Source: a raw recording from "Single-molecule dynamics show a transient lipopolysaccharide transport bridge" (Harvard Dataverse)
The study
The authors label one subunit of the machine (LptA, B, C, D or E), which carries LPS from the inner to the outer membrane, and film it in bacteria (inferred to be live Escherichia coli) by TIRF, which lights only the side of each cell next to the coverslip. Some sets change LptC or inhibit LpxC; this one is untreated.

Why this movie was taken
It is one of many recordings collected at 0.1 s per frame to track single molecules of each subunit. Yellow to white: LptC, the inner-membrane-anchored subunit (tag and dye unknown). Blue: cell bodies from one inverted phase-contrast still taken about 19 s earlier, repeated in every frame, so it cannot show change and may be offset. 150 frames, 0 to 15.2 s, the start of a 51 s recording; no stimulus. Spot-rich 30.7 µm square, enlarged to 0.080 µm per pixel, lightly smoothed, static background subtracted, fixed contrast (brightest objects saturate), no bleach or drift correction. Spots are diffraction-limited and may vanish by bleaching, blinking or leaving the lit zone; some may be dye on the glass.

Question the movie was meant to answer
Where are LptC spots relative to the cells, and how does each behave over time, in position and in persistence?

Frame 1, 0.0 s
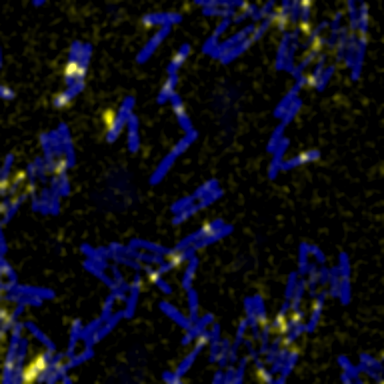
These rod-shaped bacteria, probably live *E. coli*, keep their outer membrane sealed by exporting LPS from the inner membrane, where it is made. From other work, the ATPase LptB drives LptF and LptG to extract LPS from the inner membrane. LptC, held there by one transmembrane helix, passes it to LptA, whose folded domains bridge the periplasm to LptD and LptE in the outer membrane. An LptC molecule outside a bridge should diffuse within the inner membrane, whereas one locked into a bridge should be restrained by the far less mobile outer membrane. Tracking LptC can therefore probe how long bridges last, although slow motion alone would not prove bridging.

At this instant, detectable LptC is sparse and uneven: many cells in the clusters and chains carry no clear spot, while others have one or a few along the body or near an end. Patchy labelling, bleaching or LptC outside the lit side could leave cells blank, so they need not lack the protein. The brightest patches, such as the elongated one in the crowded lower-left group, probably hold several molecules. One bright spot lies just beside a cell, and could be dye on the glass or a cell displaced since the earlier still. Mobility cannot yet be judged.

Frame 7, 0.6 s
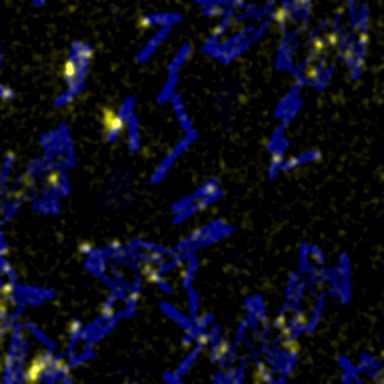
LptC already shows a mix of behaviours. At a rod's end in the central cluster, close to where other cells meet, one spot wanders by only about 0.03 µm over the full 0.6 s, so this LptC looks held, perhaps by the bridge, although 0.6 s is too short to show that. Two others are looser: the bright signal in the paired cells at upper left stays local but is elongated by 0.6 s, as expected for more than one emitter, and the one at the end of a rod near the top drifts slightly. A freely diffusing single-helix inner-membrane protein would probably wander further than any of these.

Other signals turn over within a few tenths of a second. The spot at the tip of the thin rod below those paired cells fades by 0.3 s, and the spots along the zigzag chain are gone by 0.6 s. Meanwhile two spots emerge in the lower-left chain around 0.3 s and persist, so bleaching alone cannot explain the turnover; diffusion around the cell or dye blinking could.

The off-cell patch stays put while signal on the adjoining cell comes and goes from 0.1–0.2 s and brightens at a shifted position by 0.5–0.6 s, perhaps mobile LptC or several dyes.

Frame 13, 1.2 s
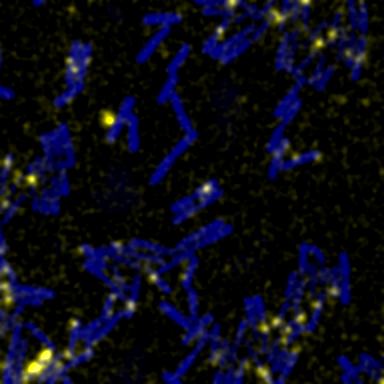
LptC's visible stays are now ending at different times, and loss of signal need not mean a bridge came apart. The bright signal in the upper-left paired cells holds its place until 0.7 s and dims sharply by 0.8 s, leaving faint, changing signals in those cells. The rod-end spot near the top fades by about 1.0 s. The abrupt drop resembles dye bleaching, but release and rapid diffusion could look similar.

The central-cluster spot still wanders by less than 0.05 µm through 1.2 s. Single-helix proteins in this membrane diffuse at roughly 0.05–0.4 µm² per second [PMC4276291], which would carry a free one about half a micrometre or more in that time, so this LptC is the better candidate for a bridge-bound molecule. In the nearby isolated pair, LptC dims at 0.9 s and then brightens while creeping along the cell, about half a micrometre from its 0.8 s position by 1.2 s. That suits LptC sliding in the inner membrane better than a blink by a restrained molecule.

The compact spot beside the off-cell patch is gone by 1.1 s while the patch remains, so they are probably separate emitters.

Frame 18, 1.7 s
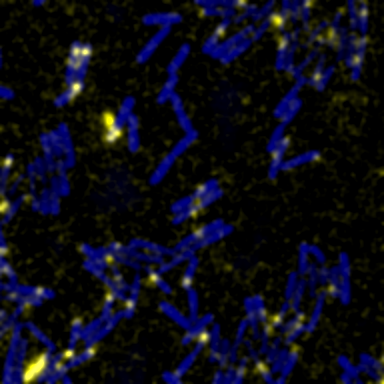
LptC's two behaviours now separate more clearly. In the central cluster, the rod-end spot near the meeting cells has still not left its place at 1.7 s, strengthening the case for restraint, perhaps by a bridge, although dye on the glass could also stay put.

In the upper-left paired cells, a signal on one side shifts roughly half a micrometre toward the upper end over 0.5 s, in small steps. This would suit LptC diffusing in the inner membrane, if it is one molecule throughout. Its neighbour's larger jump at 1.5 s could equally be a different molecule. From then, both stay near the ends, too briefly to call captured. LptC also brightens from about 1.5 s where the pair meets the thin rod below it. That is some 1.5 µm from the spot that vanished at that rod's tip, so it is probably a different molecule.

Other stays end: the left-cluster spot fades by about 1.5 s. In the isolated pair, LptC dims from 1.4 s while still creeping, now nearly 1 µm from where it stood at 0.8 s. Beside the persistent off-cell patch, new signal appears by 1.7 s at the adjoining cell's edge, of uncertain origin.

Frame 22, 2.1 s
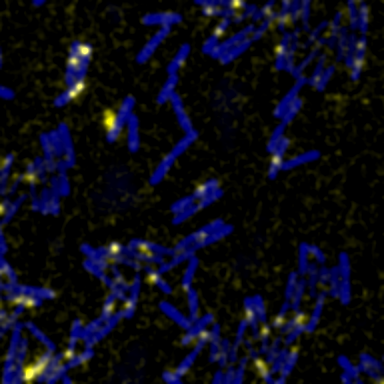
LptC near the off-cell patch behaves like a freely moving inner-membrane protein. At 1.7 s two lobes lie by the adjoining rod's end; by 1.9 s one bright signal lies over half a micrometre farther along the rod, beside the patch, and it is gone at 2.0 s. If one of the lobes moved there, that speed suits LptC outside a bridge, though several dyes could also have switched. The signal follows the cell, so it is unlikely to be dye on the glass, though the still patch may be.

In the upper-left pair, LptC instead stays near one upper end, now for about 0.6 s since 1.5 s. Restraint is more plausible there, but the curved pole foreshortens movement in projection. Its neighbour leaves the end by 1.8 s, and a spot farther down at 2.1 s may be another molecule. LptC at the lower end of the pair also persists through this interval.

The central cluster is mixed: the rod-end LptC seen since the start holds its position, now for 2.1 s, whereas a signal on a neighbouring rod slides about half a micrometre and fades by 2.1 s. The lower-left patch changes outline and splits into lobes, supporting several emitters there.

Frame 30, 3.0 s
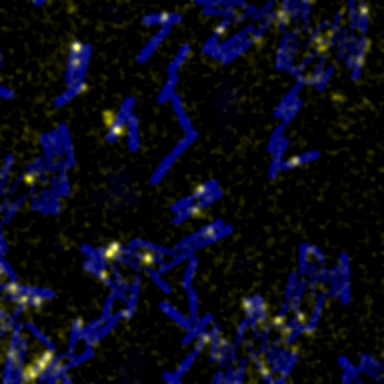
LptC's long stays are ending while others persist, so restraint looks common but each visible stay is finite. In the central cluster, LptC at the short rod's end, fixed since the first frame with a wander of only about 0.03 µm, weakens at 2.9 s and is gone at 3.0 s. It kept its brightness almost to the end, so one dye bleaching, or abrupt release followed by diffusion, would fit.

On the right of that cluster, LptC does the reverse: a signal shifts about 1 µm between 2.4 and 2.8 s and then stops moving. A mobile molecule may have been captured, or a second dye may have appeared where it now sits. Farther left, one LptC spot stays local for the whole 0.9 s, while a second wanders within roughly half a micrometre of it; their closeness at 3.0 s need not mean they interact. LptC in the left-edge cluster also stays local.

On the rod by the off-cell patch, a compact LptC spot is clear by 2.9 s as the patch dims, further evidence that they are separate emitters. The lower-left patch loses its bright end after 2.8 s, leaving a streak along the rod, as expected if some of several dyes bleached, blinked or moved.

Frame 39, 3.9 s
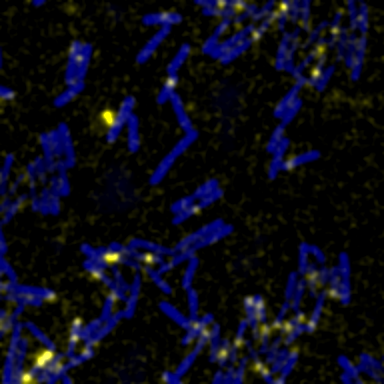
LptC is turning over at most sites, and only a few molecules remain restrained. In the isolated pair, LptC on the lower cell wanders by only about 0.04 µm over the whole 0.9 s, and the right-hand spot in the central cluster, which arrived at 2.8 s, by about 0.06 µm, so both are good bridge candidates. In contrast, LptC on the short side rod of the right-hand chain shifts roughly 1 µm along the cell by 3.5 s, as expected for free diffusion in the inner membrane if it is one molecule.

Farther left in the central cluster, the upper of the two close spots fades by 3.6 s, while the lower signal dims, returns and becomes a side-by-side pair, so several molecules share that area and none is clearly held.

The left-edge spot disappears by 3.3 s. Another appears about 3 µm away, probably a different molecule. LptC also leaves the upper-left pole by 3.5 s, while labelled LptC newly lingers at a zigzag-chain junction. The off-cell patch brightens after its neighbour fades, again behaving independently.

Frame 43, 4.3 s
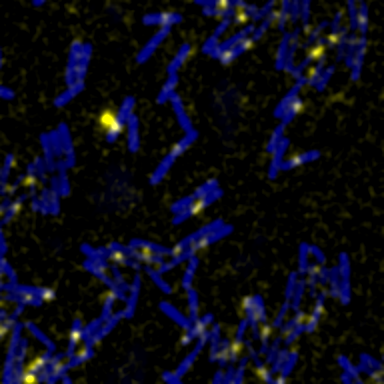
LptC starts to move from a place where it had been held. In the central cluster, the right-hand bridge candidate keeps its position for about 1.4 s through 4.2 s, then at 4.3 s its signal lies roughly 0.4 µm higher and stretches out, with nothing bright left behind. This looks like release and diffusion, as a finite stay in a bridge would end, although one molecule dimming as another appears is not excluded. The side-by-side pair there becomes one compact spot by 4.2 s and is much dimmer at 4.3 s, as expected if several dyes switch off or leave.

LptC in the isolated pair has kept its place for roughly 1.3 s and remains a bridge candidate. On the short side rod, a signal creeps over half a micrometre along the cell.

LptC at the zigzag junction fades by 4.3 s, overlapping from 4.1 s with a brief spot farther down the chain, so these are separate molecules. Beside the off-cell patch, LptC-like signal reappears on the adjoining rod at about 4.2 s.

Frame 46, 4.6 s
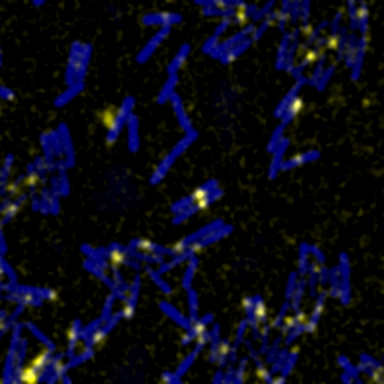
Two of the best-held LptC signals are now on the move. On the lower cell of the isolated pair, the spot that kept its place for about 1.4 s dims at 4.4 s and then brightens about 0.7 µm farther along the rod by 4.6 s, passing through positions between. It may have left a bridge and diffused, or one dye may have dimmed while another LptC came into view. A second LptC emerges at 4.5 s and lies about 0.7 µm away by 4.6 s, probably in the adjacent cell, so an interaction is unlikely.

In the central cluster, the right-hand signal steps on by another 0.7 µm in the same direction, so it has gone from held to mobile in 0.4 s. That is what release from a bridge into the inner membrane should look like, if it is one molecule. The left-hand signal brightens again within about 0.4 µm of its earlier place, from movement or exchange of molecules.

LptC in the right-hand chain brightens at 4.4 s and stays put, while the short side rod's signal stops creeping. The off-cell patch and its neighbour both fade, which does not show that they are linked.

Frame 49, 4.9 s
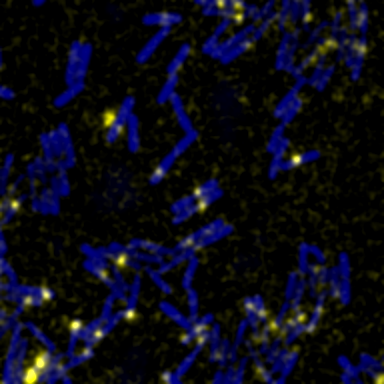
LptC in the lower-left chain shows restrained and mobile behaviour within a few micrometres. Two spots there stay local for 0.3 s. A third shifts step by step, about 0.8 µm in all, toward the end of its short rod, as expected for LptC diffusing in the inner membrane. Three similar steps do not show directed transport. On the left-edge rod, LptC near the tip moves inward about half a micrometre by 4.8 s, while its neighbour barely moves.

In the central cluster, the left-hand signal peaks at 4.7 s and ends roughly 0.4 µm away, so it is not firmly held.

The right-hand chain's bright LptC vanishes abruptly between 4.7 and 4.8 s, so its fixed stay was brief; bleaching, blinking or release would fit. The short side rod's LptC brightens in place at 4.8 s, having moved little since 4.3 s, so it may be newly restrained. A spot also appears near the zigzag chain's lower end from 4.7 s, too recently to judge.

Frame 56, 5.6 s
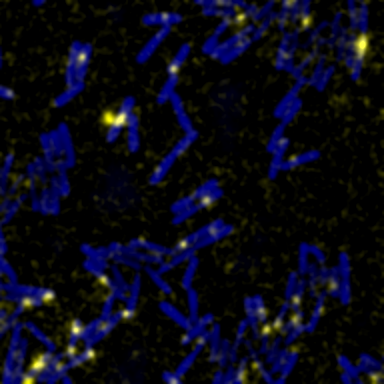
LptC again shows long stays beside quick turnover. In the lower-left chain, LptC where two rods meet keeps its place to within about 0.03 µm from 4.8 to 5.4 s, making it a good bridge candidate, then shifts roughly 0.3 µm by 5.6 s. Farther down that chain, another LptC spot reaches its place by 5.1 s and stays within about 0.1 µm through 5.6 s. Nearby, LptC on a narrow rod appears at 5.0 s and is gone by 5.5 s. A bright LptC spot at that chain's left side drops sharply by 5.0 s, leaves only weak signal, then brightens within about 0.4 µm at 5.6 s. Blinking of slow LptC or arrival of another molecule would fit.

On the rod beside the still off-cell patch, LptC is visible from about 5.0 s and shifts inward from the end by over half a micrometre by 5.6 s, mostly after 5.4 s, as expected for diffusion in the inner membrane.

In the upper-left pair, LptC emerges at 5.3 s and creeps slightly, too briefly to call restrained. The short side rod's LptC fades from 5.0 s, so its possible restraint was brief or its dye went dark. In the upper-right chain, LptC builds into an elongated, two-lobed signal, probably several molecules.

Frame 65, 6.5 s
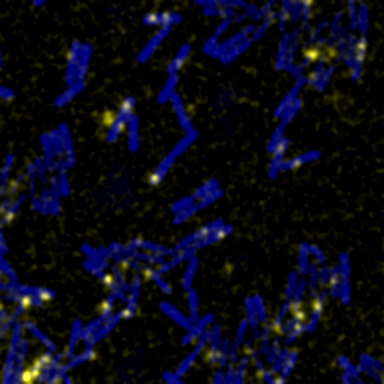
LptC shows both steady stays and travel along cells. On the left side of the central cluster, one LptC spot keeps within about a spot's width from 5.7 to 6.5 s, making it a good bridge candidate. Just below, another appears at 5.7 s and creeps about 0.7 µm away, so the two are not behaving as one assembly. The paired spots near the left-edge rod tip also stay local, apart from a brief dimming at the tip.

Beside the still off-cell patch, LptC shifts roughly 1 µm toward the rod's upper end and remains there from about 6.2 s, while weaker signal stays behind. One diffusing molecule plus another emitter would fit. LptC also settles at the zigzag chain's lower end from 6.1 s, though pole curvature can hide movement.

The upper-right elongated signal falls mainly between 5.7 and 6.1 s, leaving faint remnants, consistent with several dyes bleaching or molecules dispersing. LptC in the isolated pair is lost by 5.9 s, so that stay was brief.

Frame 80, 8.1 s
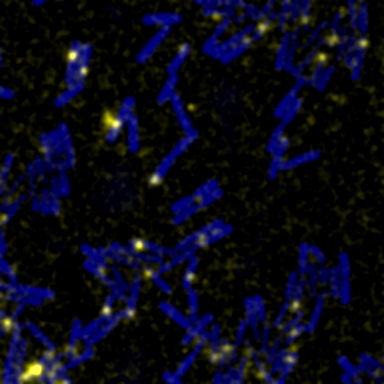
LptC's steadiest stays now outlast most of their neighbours. At the upper edge of the central cluster, LptC wanders by about 0.3 µm until 6.9 s, then brightens and locks in place from 7.0 s, moving less than 0.05 µm thereafter. A mobile molecule being captured would both stop and sharpen, though several dyes or better lighting could also brighten it. A dimmer spot at a rod junction below it is just as still for the whole interval. These are the best bridge candidates here, although dye on the glass is not excluded. LptC at a second junction, lower down, lasts equally long but wanders more, by up to half a micrometre. The left-hand bridge candidate lasts until about 7.5 s and is gone by 7.8 s, a visible stay of about 1.8 s that bleaching or release could have ended.

Lower in that cluster, signal lies over 1 µm farther along the cells by 6.7 s, while a weaker spot remains at the starting site, which is bright again by 7.4 s. Separate molecules are likelier than one. Both left-edge tip spots vanish between 7.0 and 7.3 s. LptC at the zigzag end dims at 7.4–7.8 s and returns about 0.4 µm nearer the tip, from movement or a second dye. Beside the off-cell patch, LptC's polar stay ends by 7.0 s, and mid-rod signal then lingers.

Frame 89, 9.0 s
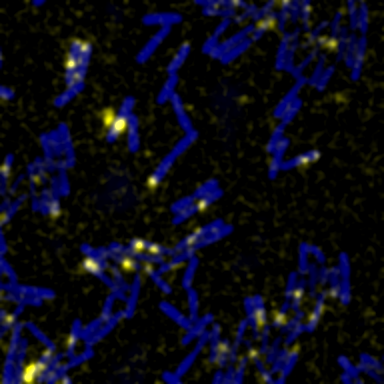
LptC's longest stays continue while fresh signal appears around them. In the central cluster, the upper-edge LptC has now been locked in place for 2 s, with a wander below 0.05 µm, strengthening its case for bridge restraint, although dye on the glass remains possible. The junction signal below it, fixed until 8.2 s, weakens around 8.4 s and begins to shift, so that stay is ending. A bright LptC spot emerges between them in height by 8.7 s and then stays local. LptC at the left end is two-lobed by 8.6 s and has shifted about 1 µm by 9.0 s, so several molecules are likelier than one moving.

In the upper-left pair, two LptC signals creep over half a micrometre along the cells, suggesting slow diffusion rather than fixed anchoring. Further signals appear near the upper ends. LptC persists at the zigzag end, nearly 3 s after appearing, but it wanders by several tenths of a micrometre near the tip and so is only loosely confined.

Beside the off-cell patch, LptC nearly disappears at 8.4 s, returns by 8.7 s and brightens sharply at 9.0 s. A blink followed by a second dye becoming visible would fit. Lower in the central cluster, two spots fade by 8.6 s, from bleaching, blinking or departure.

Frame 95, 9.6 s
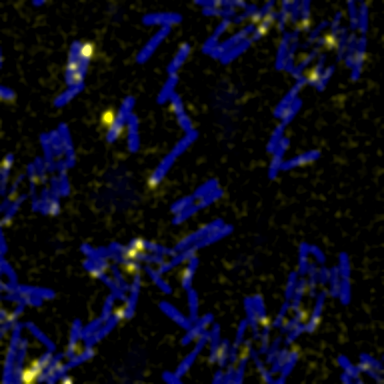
LptC in the upper-left pair goes from creeping to fixed. The signal that had been moving down along that cell reaches its lower part by 9.2 s and then stays there, wandering by only about 0.03 µm through 9.6 s while the signals above it fade and LptC flares near the upper end. If it is one molecule, this is how capture by a bridge should look.

LptC's best restrained candidate has outlasted another round of turnover. At the upper edge of the central cluster, one spot is still locked in place at 9.6 s, 2.6 s after it stopped moving. Its right-hand neighbour fades by 9.4 s as another spot becomes prominent just below-left and holds. Both are visible together at 9.3 s, so two molecules are likelier than one jump. The two-lobed left-end signal narrows to one spot by 9.2 s and then weakens, as expected if several emitters go dark or leave.

Beside the off-cell patch, LptC dims around 9.2–9.3 s, brightens near the same place, then drops sharply at 9.6 s. Bleaching, blinking or release would fit. The zigzag-end LptC dims again at 9.4 s and partly recovers in place, favouring blinking there. In the upper-right chain, LptC is newly visible at 9.4 s, too briefly to judge.

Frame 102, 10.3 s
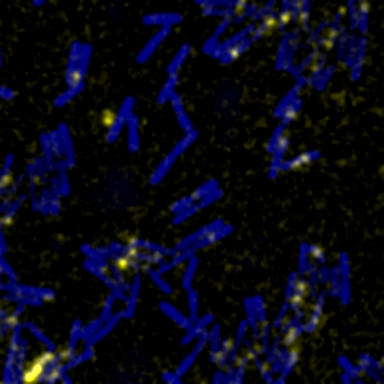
LptC's longest stays end here, so the best restrained candidates were finite too. At the upper edge of the central cluster, the stay of nearly 3 s lasts to 9.8 s and drops to faint signal by 10.0 s. LptC at the zigzag end brightens, then fades over 10.1–10.2 s, about 4 s after first appearing, though it was never so tightly held. Release from a bridge or dye bleaching would fit both; dye lifetime caps any stay that can be seen.

On the rod beside the off-cell patch, LptC returns at 9.7–9.9 s about half a micrometre nearer the rod's end than the signal lost at 9.6 s, and is gone at 10.0 s. This is movement or a different molecule, not a blink in place.

In the upper-left pair, the upper-end flare fades by 10.0 s, whereas LptC lower in the pair keeps the place where it stopped at 9.2 s, with a wander of about 0.02 µm, making it the new best bridge candidate. In the middle of the central cluster, signal shifts over half a micrometre by 10.3 s, from movement or exchange of molecules.

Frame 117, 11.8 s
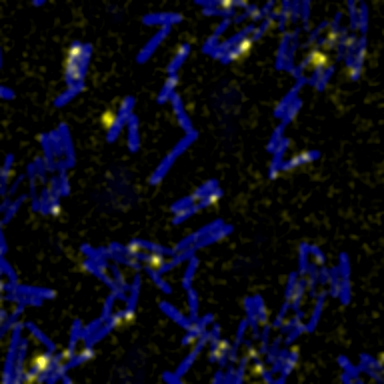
LptC keeps cycling between restrained and mobile or dark states, and cells that had been dark regain signal. In the upper-left pair, the lower bridge candidate keeps its place to within about 0.04 µm through 11.7 s, about 2.5 s since it stopped creeping, and then dims. LptC near the upper end appears by 10.7 s and lingers, but its changing pattern suggests several molecules. In the upper-right group, another LptC spot, present from 10.4 s, is equally still to the end of the interval; it lies close to a rod's end, so dye on the glass is possible.

On the short side rod, LptC wanders by only about 0.06 µm from 10.4 to 11.7 s, a new bridge candidate. By 11.8 s stronger signal lies nearly 1 µm outward while some remains, so a second emitter is likelier than one release. LptC at the left-edge rod tip also stays local for about 1 s before fading, though pole curvature may hide motion.

The lower-left patch shrinks by 11.0 s, lengthens at 11.3 s and contracts again. That reversal favours blinking or movement over bleaching alone. LptC reappears in the zigzag chain and isolated pair, so their blank spells did not mean absent protein.

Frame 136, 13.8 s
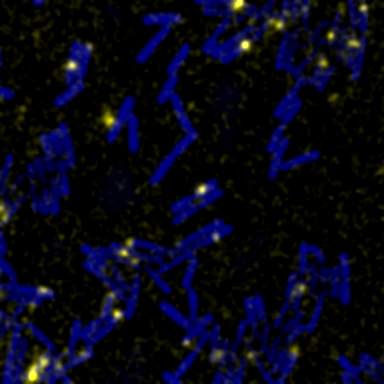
LptC again shows persistent stays amid rapid turnover. In the upper-right chain, LptC wanders by only about 0.07 µm for the full 2 s, dimming near 12.4 s and recovering in place, while the streak beside it fades. Blinking of restrained LptC fits, making this a good bridge candidate, though several dyes could share the site. The still spot in the neighbouring upper-right group also keeps its place throughout, now for over 3 s.

Lower in the central cluster, LptC brightens at 13.2 s, signal lies about 1.6 µm away at 13.5 s, and the first site is bright again at 13.8 s. One molecule shuttling that far so quickly is unlikely; separate dyes becoming visible in turn fit better. The left-edge rod tip likewise flares at 13.2 s and largely fades by 13.5 s.

In the isolated pair, LptC brightens and creeps roughly half a micrometre by 13.8 s, favouring slow diffusion over fixed anchoring. On the short side rod, the signal shifts inward by about half a micrometre by 12.1 s and is dark by 13.0 s, ending its candidate stay by movement first. The lower-left patch keeps changing outline, as several emitters would.

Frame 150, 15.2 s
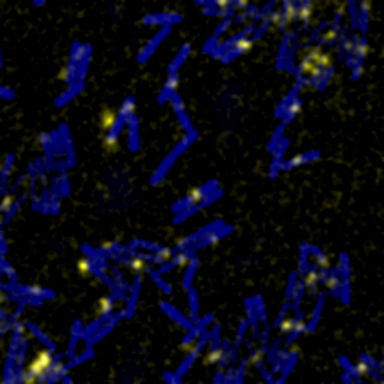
LptC ends the clip as it began, with mobile molecules, local stays and dyes going dark side by side. In the central cluster, one signal steps about 1.1 µm along the cells from 14.3 to 15.2 s, dimming as it goes, as expected for LptC diffusing in the inner membrane if it is one molecule. Beside its starting point, the upper-edge LptC stays local through 15.0 s and is lost by 15.2 s.

Blinking or exchange looks common. At that cluster's left end, LptC is bright at 14.0 s, absent at 14.3 s, then recovers within about 0.4 µm. In the isolated pair it weakens from 14.1 s, goes dark around 14.5 s and returns nearby by 15.0 s. Lower in the cluster, two sites are lit together at 15.0 s, supporting separate emitters over a shuttling molecule.

The bright LptC in the upper-right chain holds through 15.2 s, apart from brief elongation, so it remains a bridge candidate. In the group beside it, the still spot has kept its place for 4.8 s and outlasts the clip. The upper-left pair's later, looser stay ends by 14.5 s. These stays fit finite bridge restraint, but dye loss also limits them, so they do not measure bridge lifetime.

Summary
From other work, LptB powers LPS extraction from the inner membrane by LptF and LptG, and LptC passes LPS to the LptA bridge leading to LptD and LptE in the outer membrane. LptC should diffuse when outside a bridge and be held locally within one. Here, labelled LptC behaved in both ways without a stimulus. Most signals that could be followed for 0.8 s or more spread over about 0.17 µm and many travelled along rods, as in the isolated pair at 0.8–1.5 s and the central cluster at 14.3–15.2 s. A few were far stiller, wandering only 0.03–0.06 µm: for 2.9 s at a rod's end in the central cluster (to 2.9 s), 2.8 s at that cluster's upper edge (7.0–9.8 s), about 2.8 s in the upper-left pair (9.2–12.0 s), about 4.6 s in the lower-right group (0.4–5.0 s) and at least 4.8 s in the upper-right group (10.4–15.2 s). The 4 s stay at the zigzag end was looser. Some signals seemed to change state: one in the central cluster moved about 1 µm, was held from 2.8 to 4.2 s, then moved off again, and one in the upper-left pair crept until 9.2 s and then stopped. Capture and release would look like this, but exchange between molecules is not excluded. Some cells without clear signal later regained it, so they had not lacked labelled LptC. Still LptC probably includes bridge-bound molecules, but no bridge was seen directly.

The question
The movie answers this partly. LptC spots lie along cell bodies, near ends and where rods meet, with no obvious single preferred site (0.0, 4.9 and 15.2 s). Some lie off the cell outlines, where the earlier still may be misplaced or dye may sit on glass. Many signals last only tenths of a second, while others stay local for one to several seconds. Staying within a spot's width, about 0.6 µm here, is weak evidence of restraint, because even a mobile inner-membrane protein can be confined to about that range [TonB, PMC5147803]; the few signals that wander under 0.1 µm are better candidates. In a companion recording of outer-membrane LptE, 84% of followed signals were that still, against 14% of LptC here and 19% in a second untreated LptC recording. The stillest LptC therefore moves as little as an outer-membrane subunit, as a bridge would require, though dye on the glass would look the same. Without photobleaching controls or a second labelled subunit, disappearance cannot be read as release, nor stillness as bridging. Crowding also makes molecular identity uncertain.

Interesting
1. LptC signals return near earlier sites, including the short side rod (3.0, 4.9 and 15.2 s, within about 0.2 µm) and the isolated pair's upper cell (3.0, 4.9 and 15.2 s, within about half a micrometre). Reused bridge sites are possible, but confidence is low: blinking or chance could explain it, and the side rod is also lit elsewhere along its length. Compare recurrence with randomised positions, and film LptC alongside LptD.

2. Many LptC spots remain visible at 15.2 s although most stays last seconds or less; the number per frame falls only by about a quarter, from roughly 35 to 26. Entry into the lit zone, dye recovery or fresh labelling may replenish them. I am fairly confident of the replenishment, but not its cause. Count spots over time in fixed and live cells, at different laser powers.

3. The lower-left patch persists from 0.0 to 15.2 s while splitting and changing length. It probably contains several emitters: clustered LptC, a damaged cell or overlapping cells. Confidence that it is an LptC cluster is low. Test with simultaneous phase contrast, a viability dye, bleaching-step counts and an unlabelled-LptC control.

